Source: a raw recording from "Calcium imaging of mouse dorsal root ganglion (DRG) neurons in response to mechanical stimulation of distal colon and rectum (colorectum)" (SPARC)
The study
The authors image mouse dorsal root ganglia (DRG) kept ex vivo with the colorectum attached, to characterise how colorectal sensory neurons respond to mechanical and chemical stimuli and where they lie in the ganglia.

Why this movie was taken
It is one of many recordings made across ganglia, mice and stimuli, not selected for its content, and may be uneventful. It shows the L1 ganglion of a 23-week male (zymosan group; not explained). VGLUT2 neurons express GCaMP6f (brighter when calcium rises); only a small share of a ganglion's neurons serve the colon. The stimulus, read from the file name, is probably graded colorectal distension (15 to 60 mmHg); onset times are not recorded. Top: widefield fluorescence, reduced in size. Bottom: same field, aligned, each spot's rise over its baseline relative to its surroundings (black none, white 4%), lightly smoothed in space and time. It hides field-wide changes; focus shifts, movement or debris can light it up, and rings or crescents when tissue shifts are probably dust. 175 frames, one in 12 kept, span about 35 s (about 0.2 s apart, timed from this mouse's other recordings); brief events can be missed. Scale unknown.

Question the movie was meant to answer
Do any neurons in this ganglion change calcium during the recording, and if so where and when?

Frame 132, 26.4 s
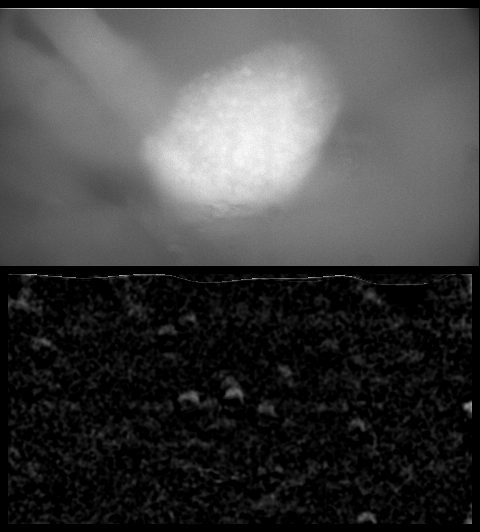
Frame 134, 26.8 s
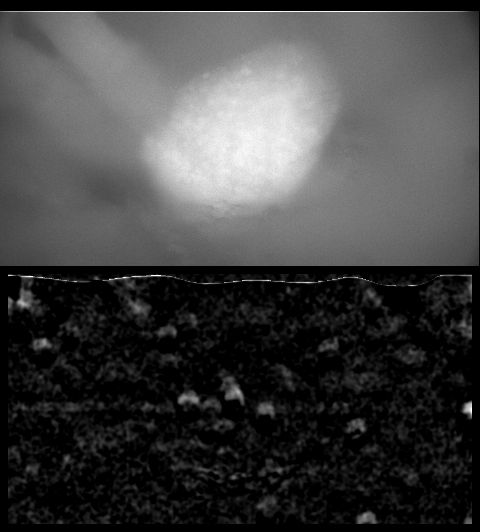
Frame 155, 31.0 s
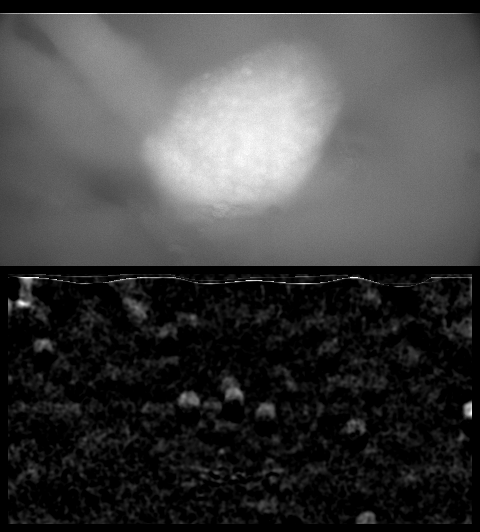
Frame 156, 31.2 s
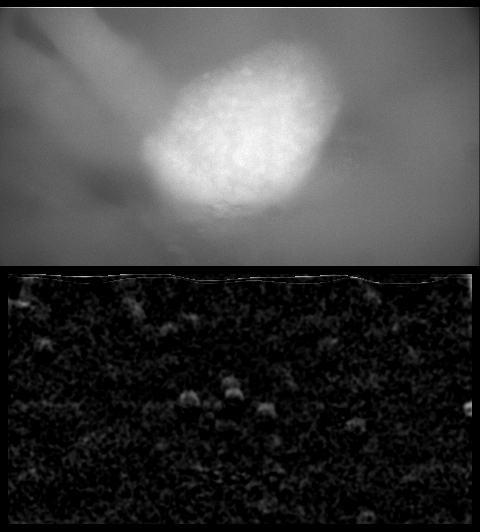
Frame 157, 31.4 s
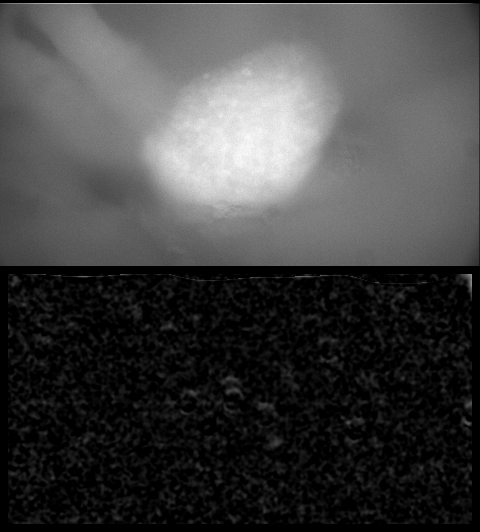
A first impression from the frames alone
A neuron is active through the hold of the largest displacement and silent once it is released. Frames: the soma is just detectable at 26.4 s, clear by 26.6-26.8 s, repeatedly active during the fourth and largest displacement, and lost in background by 31.4 s. It is not clearly active in displacements 1-3. My notes record the same site active mainly in later steps of two other distension recordings and silent under shear. Established: some splanchnic colonic afferents respond only above about 40 mmHg (PMC6288476, cited in the notes). Inference: this may be a high-threshold distension afferent. Against it: onset and offset coincide with tissue movement, it was weakly active before 1.4 s without any displacement, and the pressure is not logged.

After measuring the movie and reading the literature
Neuron bursts during largest shift, but not reliably
One small sensory nerve cell lights up in bursts during the largest tissue shift of this recording, but this "largest shift only" pattern held in just 1 of 4 recordings of the cell under gut stretching, so it cannot be called a dependable high-pressure detector.

First, what came out against the finding: the pattern "active at the largest displacement, silent on release" holds in 1 of 4 distension recordings of this cell, and the tests for a pressure threshold (logged pressure, nerve block) cannot be run here.

Colonic distension both excites a few ganglion neurons and drags the ganglion, so a spot that lights up during a shift may be a cell or motion. Here it is a cell. In the raw fluorescence, registered independently of the supplied map, local contrast averages 1.53% in the fourth displacement and under 0.2% in the first three, with 19 of 22 frames above noise against none. While the tissue is held it bursts, drops near baseline and bursts again. Motion does add texture: one of 16 neighbours reaches 0.91%, and other pixels match the spot's mean, though hardly any match its fluctuation. It also fires at the start, before any displacement.

The same spot, within a pixel, is active in all three other layer-1 distension recordings opened and flat in the one shear recording, where a weak signal could be missed. It is undetected in one layer-2 recording, a different plane.

Its timing varies. In 2d it starts late in step 2 and continues between steps. In 6d it fires in steps 3 and 4, about 2.8 s late, though there its window means are only z=1.8 and 2.3. In 7d it fires late in step 2 and after release, not in step 4, where a synthetic 2% spot would have been detected. From step 2 onward, activity inside and outside the holds is about equal in 2d and 6d, and greater outside in 7d. Step-4 locking is p=0.011 in the main movie, chosen after seeing it, and p=0.20 over the other three together; pooling all four gives 0.025, uncorrected. The cell is silent in step 1 in 4 of 4 movies, but later steps always come later in a recording, so this does not separate pressure from time.

The nearest paper, PMC7991386, uses four 5-s steps and calls afferents high-threshold muscular if they respond only at 30 mmHg and above. Activity from step 2 onward would fit that known class if displacement tracks pressure, which is inferred. Spontaneous DRG transients are also known, under paw inflammation. 

I rate irregular bursting about 48%, a distension-modulated afferent with variable response about 40%, contraction or nerve tension 8%, artefact under 3%. Seen: one real neuron with variable timing in one mouse. Untested: what drives it. What may be new is only that variability.

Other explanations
1. Irregular bursting, coincident with step 4 here (reading a): about 48%. FOR: equal activity in and out of holds in 2d and 6d, more outside in 7d; early burst. AGAINST: onset and offset within a fraction of a second of step 4 in main; silent in step 1 in 4/4 and in shear. Later steps always come late in the recording, so time and step number are confounded.
2. Distension-modulated afferent with variable response (reading b): about 40%.
3. Drive by colonic contraction or nerve tension: about 8%. FOR: peaks about 1-1.5 s apart, delayed onsets. AGAINST: no contraction trace seen; untested.
4. Motion, focus or dust as main cause: under 3%. FOR: starts and ends with the shift; a neighbour at 0.91%; other pixels match its hold mean. AGAINST: bursts without shift, early burst, 7d. A contribution of up to about 0.4% to the hold baseline cannot be excluded.
5. Bleed-through from the bright cell in 7d: under 2%; 120 px away, r=0.02.

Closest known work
Nearest: PMC7991386 (opened in part): same preparation, sensor, stimuli, and HT muscular class in thoracolumbar ganglia; differs in reporting class proportions, not repeatability of one cell. PMC6513768 (opened in part): same laboratory and method, L5-S1; HT = threshold above 20 mmHg, 18.2% of L6 afferents. PMC6288476 (opened in part): review; splanchnic serosal/mesenteric afferents respond above 40 mmHg; nerve recordings. PMC11017743 (opened in part): spontaneous calcium transients in mouse L4 DRG with paw inflammation, silenced by lidocaine; known kind for the leading reading, but in vivo and cutaneous. PMC4983623, PMC4220011: search abstracts only. Left as possibly new: only how one L1 cell's responding step varies over 4 recordings, in one mouse.

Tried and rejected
Projection, averaging or excerpting: the bottom panel subtracts surroundings and smooths in space and time, but the signal is present in the raw top panel, so the map did not create it. Keeping 1 frame in 12 can alias burst rhythm, hide brief events in steps 1-3 and blur latencies below 0.2 s; it cannot invent a spot bright in 19 of 22 frames. My own Gaussian contrast could turn motion texture into a static offset, not into bursts while tissue is held. Frame 0 is brighter field-wide, but the early burst outlasts it. 
7d as a movie without displacement: rejected; image PC1 shows steps at about 10-35, 47-71, 81-107, 116-142. 
7d step 4 blind: rejected; a synthetic 2% spot there gives z=5.3, although contrast is offset by -0.73%. In shear the same spot gives z=3.2 against a real maximum of 2.2, so weak activity there could be missed. 
Layer 2: injection is detectable, but the cell may be out of that plane. 
Folder other7 was not opened by me and is unidentified; its site is flat (maximum 0.71%), not counted. L5/L6 movies not opened: other ganglia cannot test this cell.

